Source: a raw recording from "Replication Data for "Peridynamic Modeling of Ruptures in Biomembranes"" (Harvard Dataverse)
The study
The authors combine computer modelling with experimental recordings to study the mechanics of flat lipid membranes under tension. A multilamellar lipid vesicle placed on silicon oxide in buffer self-spreads as a flat double bilayer patch: a lower bilayer on the surface, an upper bilayer on top, and the vesicle as lipid reservoir. There are no cells.

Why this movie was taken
It is one of two deposited experimental time series, from different days and not replicates; it is not a simulation. Grey is a fluorescent membrane label; brightness is inferred to scale with the number of stacked bilayers, and bare surface is black. Excitation was 543 nm; the dye, lipid and buffer composition, and temperature are uncertain or unrecorded. Top view, single confocal plane, 40x/1.25 oil, 0.318 µm/pixel (512 x 512, about 163 µm across). 102 frames, 1.635 s apart, 0 to 165.1 s; time zero is the first deposited frame, and time since vesicle deposition is unknown. No stimulus is recorded. Contrast is fixed, without bleach correction or registration; the brightest spots saturate. One plane cannot show height directly. A final, almost blank frame was removed.

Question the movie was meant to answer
How do the outline and the brightness pattern of a supported double bilayer patch change over time, if at all, and where?

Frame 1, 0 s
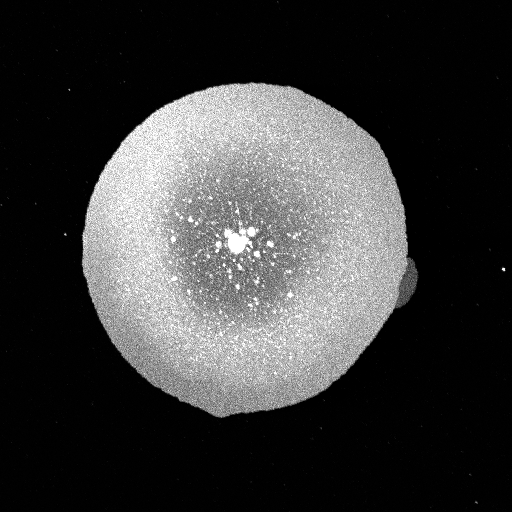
This is a cell-free membrane system. A multilamellar vesicle, probably the saturated cluster near the centre, feeds lipid into a flat patch of two stacked bilayers. In such patches, adhesion to the oxide is known to pull the lower bilayer outward. The upper bilayer slides over it and rolls around the closed edge to become lower bilayer, much like a tank tread. Lipid drawn from the vesicle against friction builds tension, highest toward the rim, and if supply cannot keep up the upper bilayer can rupture, its lipid then joining the lower bilayer on the surface. The recording asks whether and where the patch's outline and layering change.

At this moment the double bilayer is largely intact, a nearly round sheet about 104 µm across with a sharp edge against bare surface and no obvious pore. Slight corners along the rim may mark local pinning. On one flank a much dimmer lobe projects beyond it, probably single bilayer, perhaps from an early local rupture. Around the vesicle the membrane is dimmer but studded with bright spots, likely small vesicles or lipid aggregates. That gradual dimming could reflect dye distribution, membrane spacing or focus rather than a missing layer. One frame cannot show whether the patch is still spreading.

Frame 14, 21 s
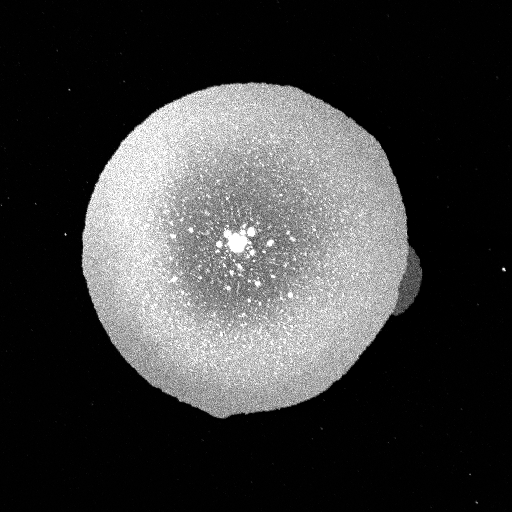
The patch is spreading mainly at one place, the dim lobe. It widens progressively along the rim from about 16 to 23 µm and its front advances only 1-2 µm, while the rest of the outline stays nearly fixed. Rolling at the closed edge is therefore stalled or too slow to resolve here, perhaps because tension and friction now nearly balance adhesion.

The lobe's steady, roughly half-level brightness supports a single bilayer. The upper bilayer has probably opened along this part of the rim, so that adhesion can pull lipid onto bare oxide as one layer. Sideways growth suggests the opening is lengthening along the rim, but the frames cannot show whether the lipid comes from the upper bilayer or along the lower one.

Around the vesicle, some spots shift while others stay put, so some aggregates are probably mobile or loosely tethered and others pinned. They show no clear net flow. The dim central zone persists without a sharp-edged pore.

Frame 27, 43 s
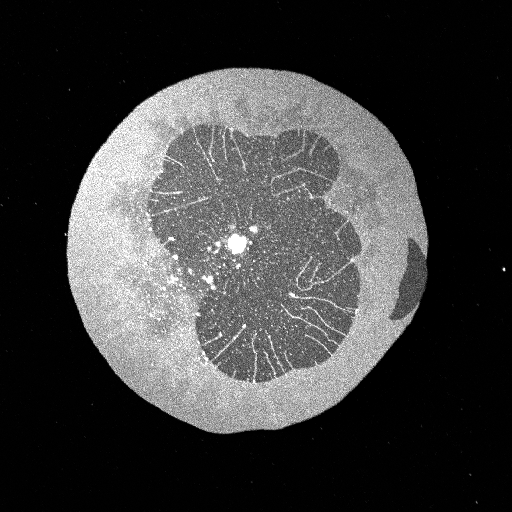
The upper bilayer has ruptured beside the vesicle, and the stalled patch has started spreading again. Nothing broke through at 36 s. At 37.6 s a sharp-edged, lobed pore about 57 × 36 µm had already opened from the vesicle toward the side with the rim lobe, while the rim had barely begun to move. By 43 s the pore surrounded most of the vesicle and spanned about 67 × 81 µm, at a single-bilayer level, and the patch had widened from about 104 to 115 µm. The pore probably relieved tension that had balanced adhesion, letting upper-bilayer lipid slide outward and roll under the rim. The pore's area falls from nearly five times the patch's gain at 37.6 s to about 2.2 times by 43 s. Release at the pore thus leads, then settles near the factor of two expected if this lipid supplies both layers of the new rim.

Rounded lobes meeting at cusps suggest the pore edge retracts unevenly past pinned sites. The bright threads left behind it are probably lipid nanotubes or thin ribbons of upper bilayer; nanotube networks are known to form when such a bilayer ruptures (PMC13365509). On one flank the upper bilayer survives, crowded with aggregates, perhaps pinned there.

The rim lobe barely advanced; the neighbouring double bilayer caught up with its front.

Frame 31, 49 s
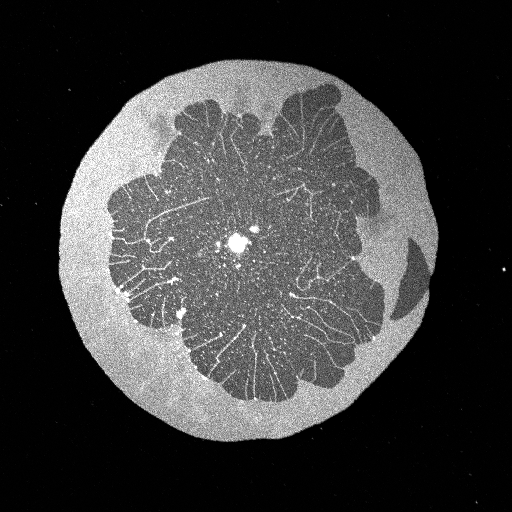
The upper bilayer keeps retracting outward from the vesicle and feeding the spreading rim. In about 6.5 s the pore grows from roughly 68 × 82 to 88 × 101 µm, while the patch widens only from 115 to 121 µm. By rough area the pore still gains about twice what the patch does, again fitting transfer of upper-bilayer lipid into both rim layers. The rim is advancing more slowly than just after rupture, probably because tension is relaxing.

Several cusps hold their position while new lobes bulge out between them, which strengthens the case for pinning. Threads lengthen at the retreating edge while their inner parts mostly stay put, as expected of strips pinched off from the upper bilayer and held at fixed points.

The aggregate-rich flank let go between 46 and 49 s, carrying bright clumps outward with the edge, so its pinning was only temporary.

The double bilayer is now closing around the single-bilayer rim lobe, whose inner boundary has not moved.

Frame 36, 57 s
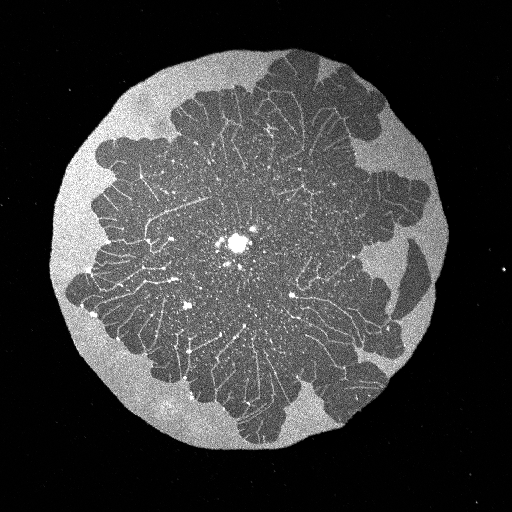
The retracting pore edge has now reached the outer rim, breaking the continuous ring of upper bilayer into separate segments. From about 54 s, lobes reach the rim on the flank where the old single-bilayer lobe sits, and by 57 s there are several contacts, so single bilayer borders bare oxide directly. There the upper bilayer is used up and cannot roll under. The outline is already flattened or notched at some contacts, suggesting local arrest, while the intact double bilayer still spreads, widening the patch from about 121 to 127 µm, slightly slower than before.

The pore edge has become more finger-like: new lobes push ahead while wedges of upper bilayer lag between them, probably held at pins. Threads lengthen and branch behind the edge. On the formerly aggregate-rich flank, one large clump was left behind while others still ride at the edge, so adhesion to the lower membrane probably varies among them.

Double bilayer spreading from both sides closes over the front of the old rim lobe at about 56-57 s, leaving a notch in the outline. The lobe is now an enclosed single-bilayer window, and only a narrow neck of double bilayer separates it from the pore. This shows the double bilayer outrunning a single-bilayer front beside it.

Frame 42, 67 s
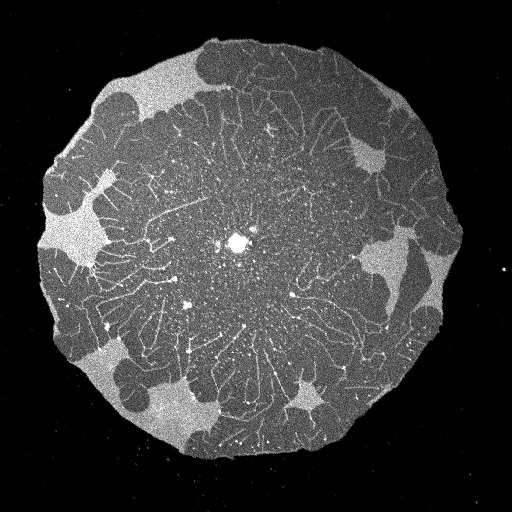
The upper bilayer is now breaking into isolated islands as the pore edge reaches the rim on all sides. Lobes that touch the rim turn and run along it in both directions. One reached it near 60 s, and one of its fronts has since gone roughly 12 µm sideways, pinching the ring into separate reservoirs. At least two islands are cut off from the rim and sit within single bilayer. Their concave sides and cusps with attached threads suggest that pinned sites hold them against further retraction.

The patch still widens, from about 127 to 135 µm, and becomes polygonal: single-bilayer stretches form flattened chords, while neighbouring rim with upper bilayer bulges outward. This supports rolling of upper-bilayer lipid as the main supply. A chord can restart, however. One that was single bilayer right to its edge at 60-62 s gains a thin double-bilayer border by 64 s, about 2 µm wide by 67 s, as its edge moves out by about the same amount. The border joins the neighbouring reservoir, so lipid probably flows along the rim and rebuilds a rolling edge there.

The old rim lobe has merged with the pore at least at one end, but its inner boundary barely moves, so it is probably pinned.

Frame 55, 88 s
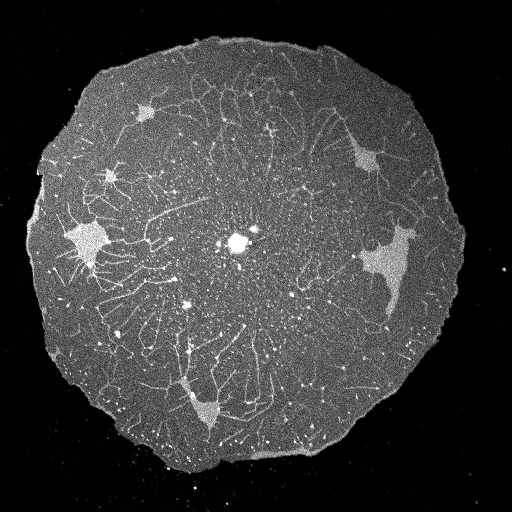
The patch is running out of rim-connected upper bilayer, so spreading has nearly stopped. It widens from about 135 to 140 µm, about four-fifths of the area gain coming before 78 s. Most remaining rim reservoirs have drained or been cut off by about 78 s, the last small ones by about 85-88 s. The outline advances mainly where they empty, notably in a new bulge several micrometres deep. The restarted chord also moves out about 3 µm by 80 s, its double-bilayer border reaching about 4-5 µm wide before it drains. Depleted stretches hold nearly still. This strengthens the case for rolling of upper-bilayer lipid, partly delivered along the rim, as the main supply.

Retracting edges cut other upper-bilayer pieces off from the rim by about 74 s. The largest of the older islands loses only about an eighth of its area, as expected if pinned at its corners. Smaller islands shrink faster; one dwindles to threads, and another's neck thins and breaks between 82 and 85 s. Pinning therefore slows retraction rather than stopping it. Edge tension probably drives this, with lipid escaping into the lower bilayer through threads or edge connections, though the route is not visible.

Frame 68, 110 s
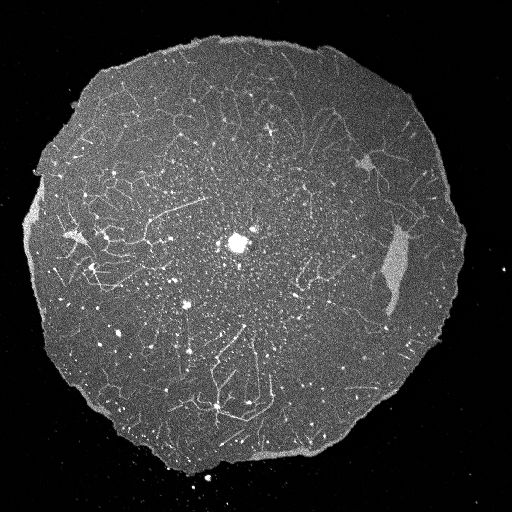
The isolated upper-bilayer islands are now disappearing while the patch widens little (about 140 to 141 µm). The smallest is gone by about 92 s. Another dwindles to nothing, and one collapses to a bright thread hub, both by 98 s. The largest on the vesicle's aggregate-rich side draws in between its corners, thins to a bridge by 103-106 s and breaks by 110 s. This concave shrinkage fits edge tension pulling against pinned corners. The largest surviving island shrinks steadily from about 200 to 136 µm² and loses its inward arm between 103 and 110 s, so its pins only delay retraction.

No sheet of upper bilayer joins the islands to the rim, so their lipid probably passes into the lower bilayer through island edges or defects. Threads still run from island corners toward neighbouring threads and the rim, and could carry some of it. Meanwhile double-bilayer-level strips lengthen from about a tenth to a quarter of the rim. Where they were already wide enough to measure, they widen by about as much as the edge moves out, so new double bilayer is being laid on bare oxide. Surplus lipid in the lower bilayer, or lipid moving along the rim, probably supplies this slow advance.

Many threads vanish or leave rows of bright dots, suggesting that they retract or break up once detached.

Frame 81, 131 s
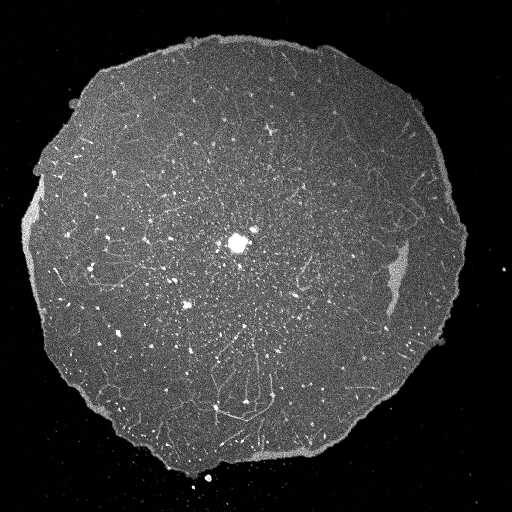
The last upper-bilayer remnants are draining into the sheet beneath, leaving nearly all of the patch interior as a single bilayer. The remaining island on the former aggregate-rich side collapses to threads by about 113-116 s. Another, near the opposite rim, shrinks to a small junction by 121-124 s and is almost gone by 131 s. The largest island loses roughly half its area, hollowing between corners. Its far tip holds, while its other end pulls free of its threads and retreats between 128 and 131 s, again fitting edge tension against pins.

Threads fade across the patch, often leaving dots, so they probably drain too; bleaching alone would not dim them selectively.

The patch stays about 141-142 µm wide, but its edge is not arrested. Double-bilayer strips now line about a third of the rim and still widen outward, while dim single-bilayer lobes up to about 3 µm across grow from several other points. Both fit a lower bilayer holding surplus lipid: the sheet probably spreads slowly onto oxide where the rim is closed, and escapes as one layer where it has opened, much as at the first rim lobe.

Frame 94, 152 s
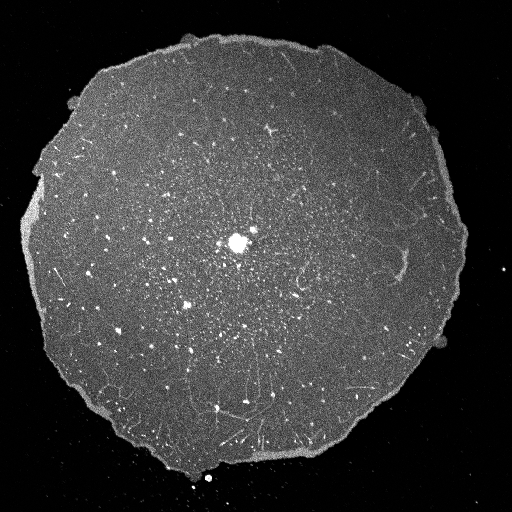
The last sizeable upper-bilayer island is breaking up and draining, so almost the whole interior is now a single bilayer. Its waist narrows by 137 s and parts by about 141 s, as expected when concave edges meet between pinned ends. The smaller piece shrinks to its far tip by 145 s and is almost gone by 149 s. The larger piece loses its inward side and becomes a curved strip about 11 µm long by 152 s, its outer side probably still pinned. No sheet-like bridge joins either piece to other double bilayer, though a faint thread still leaves the larger piece's tip. Both lose area where they sit, which favours lipid entering the lower bilayer through island edges, without ruling out drainage along the thread.

Threads keep fading, notably toward the former aggregate-rich side, while many bright knots remain.

The patch stays roughly 142 µm wide, but several rounded, dim rim lobes grow to about 4-5 µm across. Rim strips also keep widening outward, though more slowly. The sheet probably relieves its surplus lipid in both ways, as one layer at weak spots and as a double-bilayer border elsewhere, although the lipid source is not directly visible.

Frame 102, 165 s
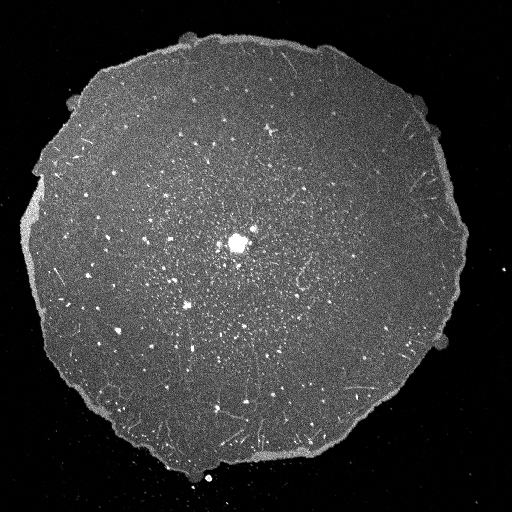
The last upper-bilayer island has drained, leaving the patch interior essentially a single bilayer dotted with threads and aggregates. The curved strip shortens by 154 s, is a small remnant at 157 s, a faint spot at 159 s and essentially gone by about 160 s. It vanishes where it sat, with no sheet joining it to other double bilayer and only a faint thread attached, so its lipid probably entered the lower bilayer. Long threads between vesicle and rim fade unevenly: several nearly disappear, while others and many knots persist, probably where pinning or sealed ends slow drainage.

Double-bilayer-level strips now remain only along the rim, lining about two-fifths of it and still widening very slightly. The patch stays about 142 µm wide, but several dim lobes enlarge slightly, the largest to roughly 6 µm across, so surplus lipid is probably still escaping at weak spots.

The vesicle remains saturated, so any lipid loss from it is hidden, but no new upper bilayer grows from it. Rupture apparently cut that supply route, and the system has nearly settled.

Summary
A multilamellar vesicle had fed a flat double bilayer. Adhesion to the oxide is known to pull such patches outward, with upper-bilayer lipid rolling under the closed edge. Until about 36 s the patch was nearly stalled at 104 µm, and only a single-bilayer rim lobe grew. By 37.6 s the upper bilayer had ruptured beside the vesicle, on the side facing that lobe. The pore soon surrounded the vesicle and grew as lobes between pinned cusps, trailing threads that are probably lipid nanotubes or ribbons, while the patch widened to 121 µm by 49 s. Upper-bilayer lipid was probably relaxing tension and feeding the advancing rim.

From about 54 s the pore edge reached the rim, cutting the upper bilayer into reservoirs and islands. Rim stretches that ran out of it flattened and slowed, though one restarted as a double-bilayer border grew along it. Most reservoirs had drained or been cut off by 78 s, and spreading nearly stopped at 140 µm by 88 s. Isolated islands then shrank between pinned points, probably draining mostly into the lower bilayer, and the last vanished near 160 s. Small lobes and narrow double-bilayer strips meanwhile grew outward at the rim. The patch ended about 142 µm wide, mostly single bilayer.

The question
The movie answers the descriptive question clearly. The outline is nearly fixed until 36 s, expands fastest just after rupture (38-41 s), becomes polygonal by 67 s and almost stops after 78-88 s, apart from slow rim lobes and strips that add about 3% to the area. Double-bilayer brightness falls to a single-bilayer level first beside and around the vesicle (38-49 s), then out to the rim (54-67 s), and last in isolated islands (88-160 s). Double-bilayer-level strips line about two-fifths of the rim at the end.

It answers the mechanism only partly. Advance where upper bilayer remains, and slowing where it is gone, support rolling, as does a pore area holding near twice the patch's gain. Tension, membrane height and lipid flow are not measured, and this is one patch.

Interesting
1. The main rupture opened beside the vesicle, although tension should be highest at the rim. In its first frame the pore already reached from the vesicle past the dim, aggregate-studded zone, so its exact origin is unresolved. Aggregates or the vesicle junction may weaken the upper bilayer there. The side is clear, the cause a guess. Repeating with cleaner vesicles and faster imaging could test it.

2. The lipid budget nearly closes. Patch area grew roughly 1.75-fold. Counting both layers, total bilayer area fell by only about a tenth, which relaxed stretch and lipid in threads could explain, and summed brightness stayed within about 5%. The vesicle may therefore have added little after rupture. I am moderately sure, as bright pixels saturate and bleaching is uncorrected. Unsaturated imaging, or a second dye in the vesicle, would test this.

3. After 88 s islands lost about 500 µm² while the outline gained about 450 µm² and rim strips a further 260-290 µm². Strips that could be measured throughout widened outward as the edge advanced, rather than folding back over it. Lipid may enter the lower bilayer through island edges and then spread at the rim, but threads, rim flow or the vesicle could also contribute. In the October patch, a different preparation, rim lobes grew while islands lost under a tenth of their area, so lobes need not depend on island drainage. Photoactivating dye in one island would trace its lipid.

